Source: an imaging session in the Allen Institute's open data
# When the mouse stops working, VIP cells in visual cortex change their timing

Forty-five minutes into an hour of watching flashed photographs, this mouse gave up. It stopped licking, stopped walking, and its pupil shrank, while the pictures kept coming. VIP interneurons are known as cells of arousal, so they might have been expected to fall silent. Instead, within two minutes, half of the 22 recorded cells had moved their activity into the blank gap before each picture.

Activity that rises just before a predictable stimulus looks like anticipation. Here the rise was steepest in an animal that had stopped responding altogether. It also came mostly from different cells than those that ramped up before pictures while the mouse worked. The session suggests that this small population holds two kinds of pre-stimulus activity, which an average would merge into one.

## The circuit and the experiment

VIP cells are inhibitory neurons, concentrated in the upper cortical layers, that express vasoactive intestinal peptide. Other work has shown that they inhibit somatostatin interneurons, which inhibit both pyramidal cells and the VIP cells themselves. VIP activity can therefore release pyramidal cells from inhibition. Running and weak visual stimuli recruit VIP cells, whereas high-contrast stimuli often suppress them (eLife 2020, PMC7591255). In the task used here, novel pictures drive them. Familiar pictures suppress them, and their activity then ramps up between pictures (eLife 2020, PMC7043888).

The 22 cells lay in one plane, 175 micrometres deep in layer 2/3 of primary visual cortex, in a four-month-old male. Their calcium was imaged 31 times a second. A photograph appeared for 250 ms, followed by 500 ms of grey, and repeated until it was replaced by another of a set of eight. Licking after a change earned water, and licking too early postponed the change. Occasionally a picture was omitted. Five minutes of grey screen came before and after the task, and ten showings of a 30-second film ended the session. The mouse had been trained on other pictures but had met this set in three earlier sessions, so the pictures were neither new nor long familiar.

While it worked, the mouse was eager and imprecise. It caught 64 of 71 changes, but it also licked at 43% of unchanged pictures once it had waited more than about two seconds. After quitting it caught none of 87. Its eye stayed open, and its pupil narrowed to 71% of its usual working diameter.

Activity below is the percentage change from resting fluorescence (ΔF/F), with stray screen light removed. The resting level includes background, so the values understate the change inside each cell. The "gap rise" is the increase over the last 300 ms of grey before a picture. The "image rise" is the increase from picture onset to about the time the picture ends. Bracketed ranges are 95% intervals within this session.

## 1. Quitting moves activity from the picture into the gap

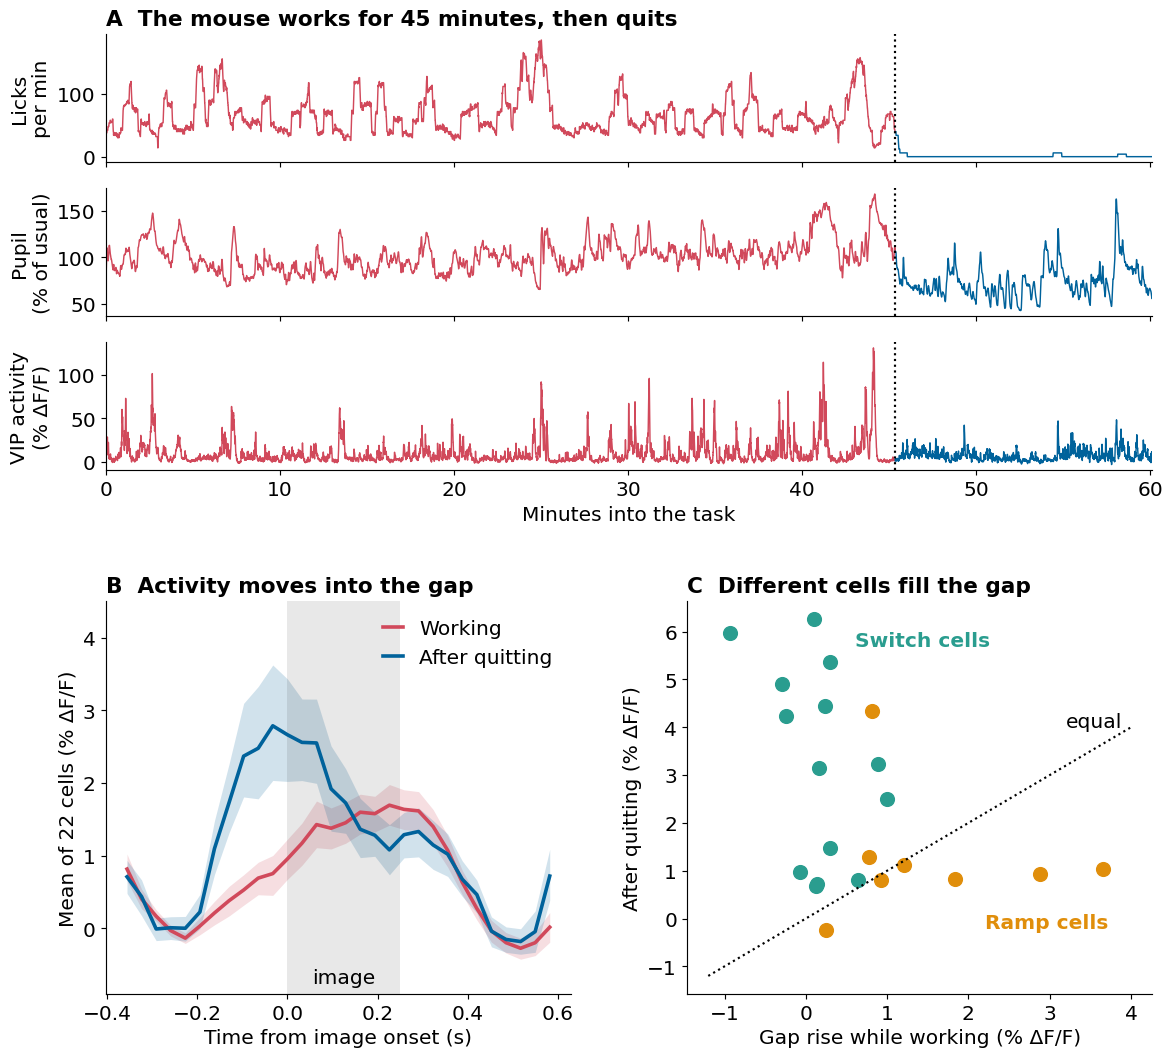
The figure shows the whole hour (A), the average cycle around one picture (B) and each cell's gap rise in the two states (C). While the mouse worked, the population peaked about 230 ms after picture onset. After it quit, the peak came about 30 ms before onset. The gap rise grew from 0.7% (0.4 to 0.9) to 2.5% (1.9 to 3.2). It increased significantly in 11 cells and decreased in two. Twenty of the 22 cells shifted earlier in the cycle, and the median shift was about 150 ms.

The typical amount of activity did not fall, with a median of 5.3% before quitting and 5.9% after. The mean fell from 10.3% to 7.5%, because the working mouse had occasional surges of VIP activity that sometimes exceeded 100%.

The new activity took the form of a burst. It began abruptly about 300 ms after a picture vanished and peaked near 470 ms. It cannot be explained by movement, since the animal was still and the brain showed almost no shift in time with the pictures. Nor is it light from the screen, which was a constant grey at that moment.

One possible mechanism is a rebound. A picture may leave the quiet cortex or its thalamic input inhibited for a few hundred milliseconds, after which activity returns in a synchronous wave. The fixed rhythm of the task would place that wave just before the next picture. This is a guess, because the gap between successive flashes was fixed, and a delay after one picture cannot be told from a lead on the next.

## 2. Two groups of cells share the gap

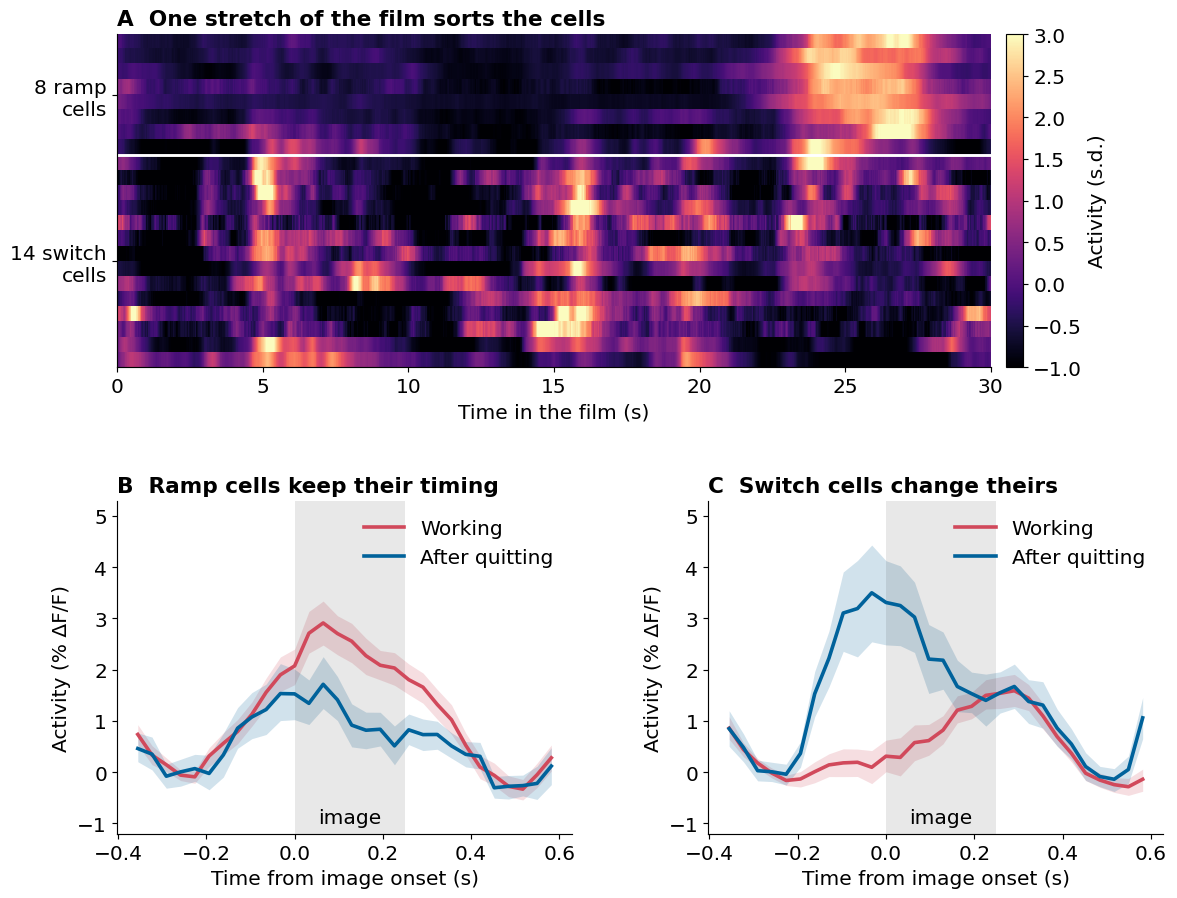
The film, shown after the task, sorts the cells (A). Eight were strongly active through one stretch, from second 23 to second 28, averaging 103% there against 25% elsewhere. The other 14 gave briefer responses at other moments and averaged 21% in that stretch against 25% elsewhere. This division, with a boundary chosen after seeing the data, largely matches how the cells had behaved during the task.

The eight, called ramp cells here, climbed before each picture while the mouse worked (B). Their gap rise was 1.5%, and on average the picture added nothing. After quitting they kept this timing, but their mean activity halved, from 13.6% to 6.3%. Their gap rise averaged 1.3% only because one of them began to burst. In the other seven it halved too.

The 14, called switch cells, responded to the picture while the mouse worked, with an image rise of 1.1% and a gap rise of only 0.2% (C). After quitting, their gap rise was 3.2%, while their mean activity stayed near 8%. They produced a large burst, above 10%, in 16% of gaps, against 3% of gaps before. The share of their inferred firing that fell in the last 250 ms of grey went from 26% to 56%, in good part because their firing during pictures halved. Across all 22 cells, those that had answered pictures best tended to burst most (rank correlation about 0.6).

The groups also differed with no pictures present. On the grey screen, ramp cells followed the pupil with a mean correlation of 0.50, against 0.18 for switch cells. Their response to the film needed more than arousal, however. At matched running speeds of 12 to 18 cm/s they reached 142% in their favoured stretch and 24% outside it. Yet the preference vanished in the one showing during which the mouse stood still through that stretch. They may need the right scene and an active animal together, much as running strengthens VIP responses to weak moving stimuli (PMC7591255).

The two groups may be the ends of a continuum. Besides the ramp cell that burst after quitting, four switch cells showed no significant increase. Molecular subtypes of VIP cells are known to differ in how brain state affects them (Nature 2022, PMC9279161), which makes cell type a plausible cause. But all eight ramp cells lay in one half of the field, along with nine of the 14 switch cells, so local differences in input are also possible.

## 3. The switch cells' timing follows arousal

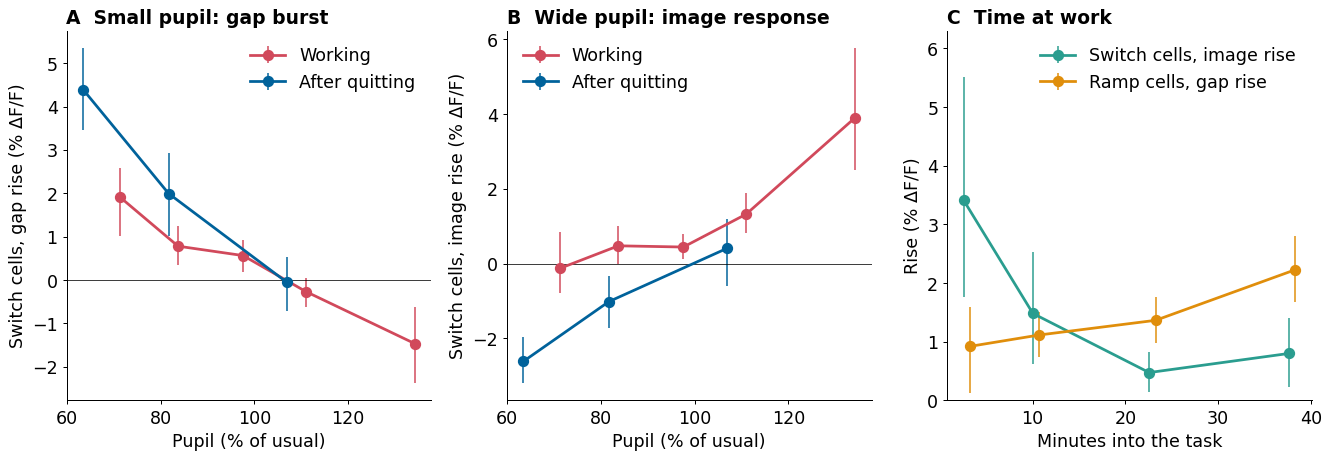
Quitting happened only once, so anything that drifted over the hour could mimic its effect. Brief changes in arousal give a better test (A). After quitting, the switch cells' gap rise was 4.4% (3.4 to 5.4) when the pupil was below three quarters of its usual size, although it weakened to 1.4% at the very narrowest pupils, below 55%. When the pupil reopened beyond 90% of usual, the rise was absent (−0.7 to 0.6), although the mouse still ignored the task. Conversely, a smaller rise of 1.9% appeared in the rare moments of the working period when the pupil fell below three quarters. The burst is therefore reversible, and it does not seem to require the animal to have abandoned the task.

The picture response ran the other way (B). In the working mouse it was 0.5% at ordinary pupil sizes and 3.9% when the pupil was more than a fifth wider than usual. Pupil size predicted this response after allowing for running, time and the picture shown, whereas running then added little. Negative values in the figure largely reflect calcium decaying from the other phase of the cycle.

Pupil size is not the whole explanation. At a matched small pupil the burst was still larger after quitting. Elapsed time could account for that remainder, so the session shows no separate effect of motivation.

A plausible mechanism is neuromodulatory. Arousal signals such as acetylcholine may bring switch cells close enough to threshold for a picture to excite them, while also damping the proposed rebound. Neither transmitter release nor the surrounding network was measured, and a narrow pupil also admits less light to the retina.

## 4. Responses to pictures wear off over minutes

In their fourth session these pictures still excited the switch cells, as novel pictures do in other work, but the response did not last (panel C above). The image rise was 3.4% in the first five minutes, 1.5% in the next ten, and 0.6% over the remaining half hour of work. The mouse ran twice as fast in those first five minutes, but its pupil was about as wide in the last half hour, and falling arousal does not explain the decline. Comparing only moments of wide pupil, and allowing for which picture was shown, the response fell from 5.9% in the first quarter hour to 1.8% afterwards. Meanwhile the ramp cells' gap rise grew from 0.9% in the first five minutes to 2.2% in the last quarter hour of work.

The film produced a faster decline (panel D below). The population averaged 76% during the first showing, which roused the mouse from rest, about 44% during the next two, and 18% over the last seven. All 22 cells declined. The pupil was near its widest in both the first and the late showings, and the mouse ran faster late, at 15 against 11 cm/s.

Within one sitting, then, the population moved in the direction that separates novel from familiar sessions in published work: less response to the picture and more activity before it. With no long-familiar pictures for comparison, this could be fading novelty or ordinary adaptation. Weakening excitatory input or growing somatostatin inhibition could each cause it. A general loss of signal is unlikely, because the largest responses came late in the session.

## 5. Ramp cells climb until a picture stops them

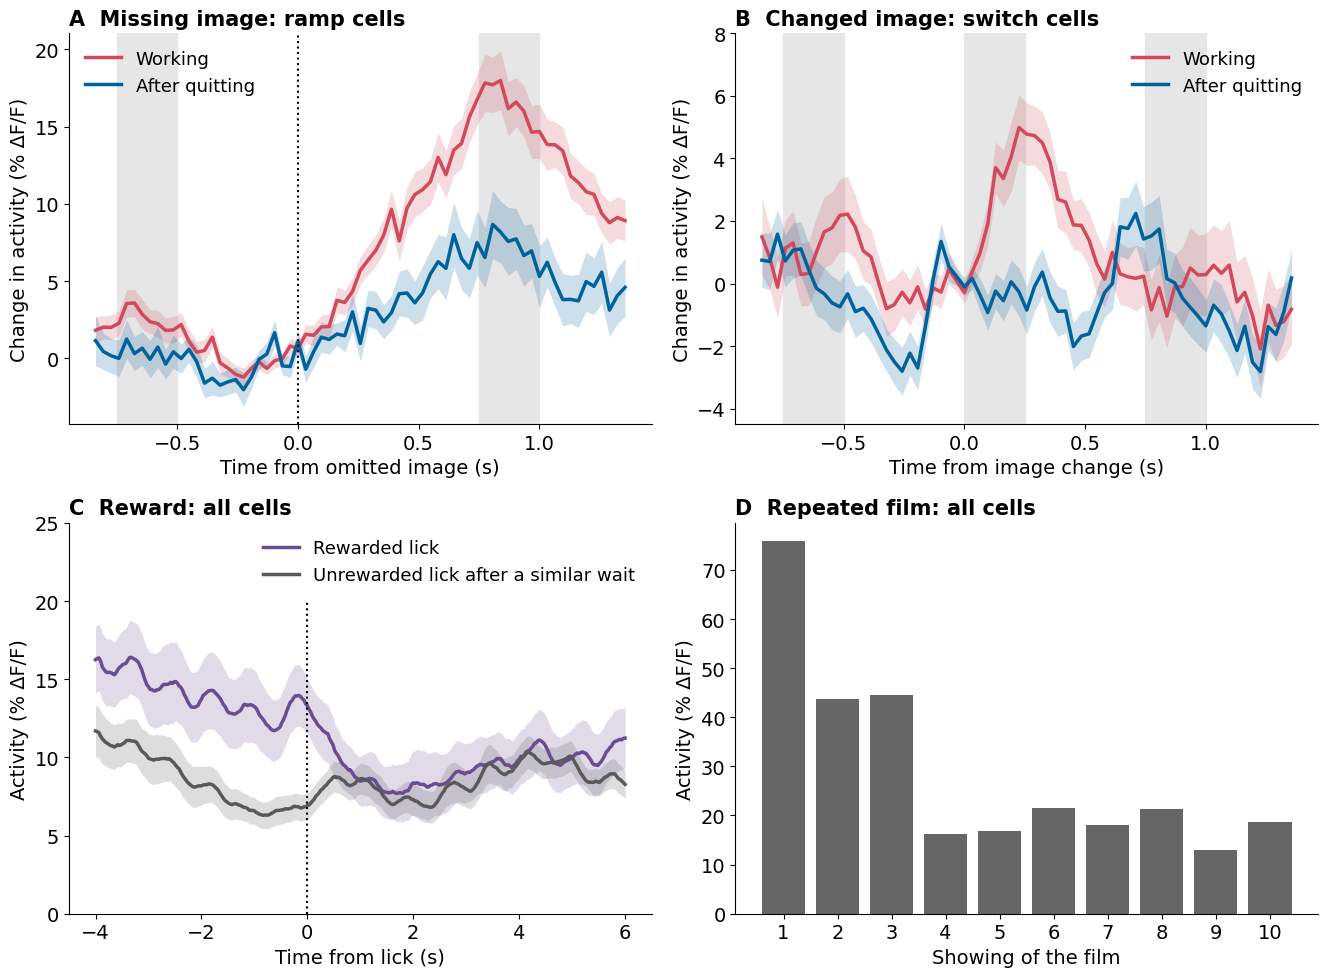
When a picture was omitted, 17 of the 22 cells increased their activity. In the working mouse, ramp cells rose by 13.2% and switch cells by 4.8%. The ramp cells' climb began before the picture was due, continued through that moment with no obvious step, and turned over about 90 ms after the next picture arrived (A). After quitting it was half as large, 6.4%. So the omission response shrank in the same state in which the gap burst grew, which suggests that the two have different sources.

The omission response did not need movement. It reached 10.1% in 23 omissions during which the working mouse neither walked nor licked. The small ramp in ordinary gaps was weaker without movement, falling to about 0.5% during such pauses.

The simplest reading is that each picture inhibits the ramp cells, perhaps through somatostatin cells, and that they recover while the screen stays blank. In support, at matched pupil size they averaged 37% on the prolonged grey screen and only 11% during the picture stream. Switch cells differed little, at 9% and 7%. Electrical recordings in this task likewise show uninterrupted ramps through omissions in visual cortex (Science Advances 2025, PMC12094227). No signal of violated expectation is needed to explain these results, although one cannot be excluded.

## 6. A changed picture excites the cells, but reward does not

In the working mouse, a changed picture gave switch cells an image rise of 4.2%, against 1.0% for the preceding repeat and 0.5% for the following one (B). Across the whole population the extra response to a change was 2.9% (1.6 to 4.3), and it was equally present when licking began only after the picture had gone. After quitting it was 0.6% (−0.4 to 1.6), smaller but not clearly absent. The effect was spread thinly, and no single cell showed it convincingly alone. Fresh, unadapted input, amplified by arousal, would explain it. It is not a simple decline with repetition, though: five to eight pictures after a change, the switch cells' response was back at 3.0%.

Reward brought no further excitation (C). Population activity fell from 12.8% shortly before the 64 rewards to about 8% one to two seconds after. It fell in 21 cells, significantly in seven, and most in ramp cells, even though the pupil widened slightly.

This does not show that reward inhibits the cells. Activity was unusually high before rewards and already declining, from about 16% three to four seconds earlier. It settled at the same level, about 8%, as after unrewarded licks that followed a similar wait. The mouse also slowed down to drink. After allowing for starting level and running, rewarded and unrewarded licks differed by an unreliable −2 percentage points (−7 to 3).

The lack of excitation contrasts with the cortex-wide activation of VIP cells by reward reported in mice learning an auditory task (eLife 2022, PMC9683790). Here reward was expected by a well-trained animal, which may matter.

## 7. Together the cells report omissions, state and which picture is showing

The cells fluctuated together. During the task the average pair had a correlation of 0.42, and one shared signal held 45% of the variance. Coupling was weaker after quitting, at 0.27, when the large surges had gone. Distance mattered little: pairs closer than about 100 micrometres correlated at 0.46, and pairs more than 250 micrometres apart at 0.38. Such broad coupling fits a common input that spans the field.

Omissions stood out clearly. On a scale where 0.5 is chance and 1 is perfect, one cell separated them from ordinary pictures at 0.61, four at 0.71, eight at 0.79 and all 22 at 0.84. Changes scored only 0.62, scarcely above the best of the shuffled controls.

Picture identity lay more in the cells' sustained levels than in their brief responses. On held-out single presentations, the rise after a flash identified the picture 20% of the time, where chance is 12.5%. The level over the whole cycle did so 13% of the time from one cell, 21% from eight and 32% from all 22. That separates a typical pair of pictures at 0.77 on the scale above. The grey gaps alone gave 30%, so light from the screen is not the cause. Each repeating picture seems to set its own balance of activity across the cells, perhaps because each cell draws on a different mix of tuned neighbours.

The animal's state also lay in the pattern across cells. Average activity in a single picture cycle could not distinguish working from quitting (0.49), but the 22 cells considered separately could (0.72). Together they also predicted 43% of the variance in pupil diameter on held-out stretches of the task.

## What this suggests about the circuit

In this one mouse, some VIP cells behaved like a tonic arousal signal that each picture interrupts. Others stayed active after the mouse quit, responding during the picture when arousal was high and in its wake when arousal was low. If both groups inhibit somatostatin cells, the alert cortex would be disinhibited during new or changed pictures, and the resting cortex mainly between pictures. That consequence is conjecture, since no target cells were recorded.

The firmer lesson is that the pattern usually attributed to familiarity, activity before the picture and a decline during it, can appear within two minutes when arousal drops, with the same set of pictures. Varying the length of the gap would test the interpretation. A rebound should keep its 300 ms delay from the previous picture, whereas true anticipation should follow the next one.

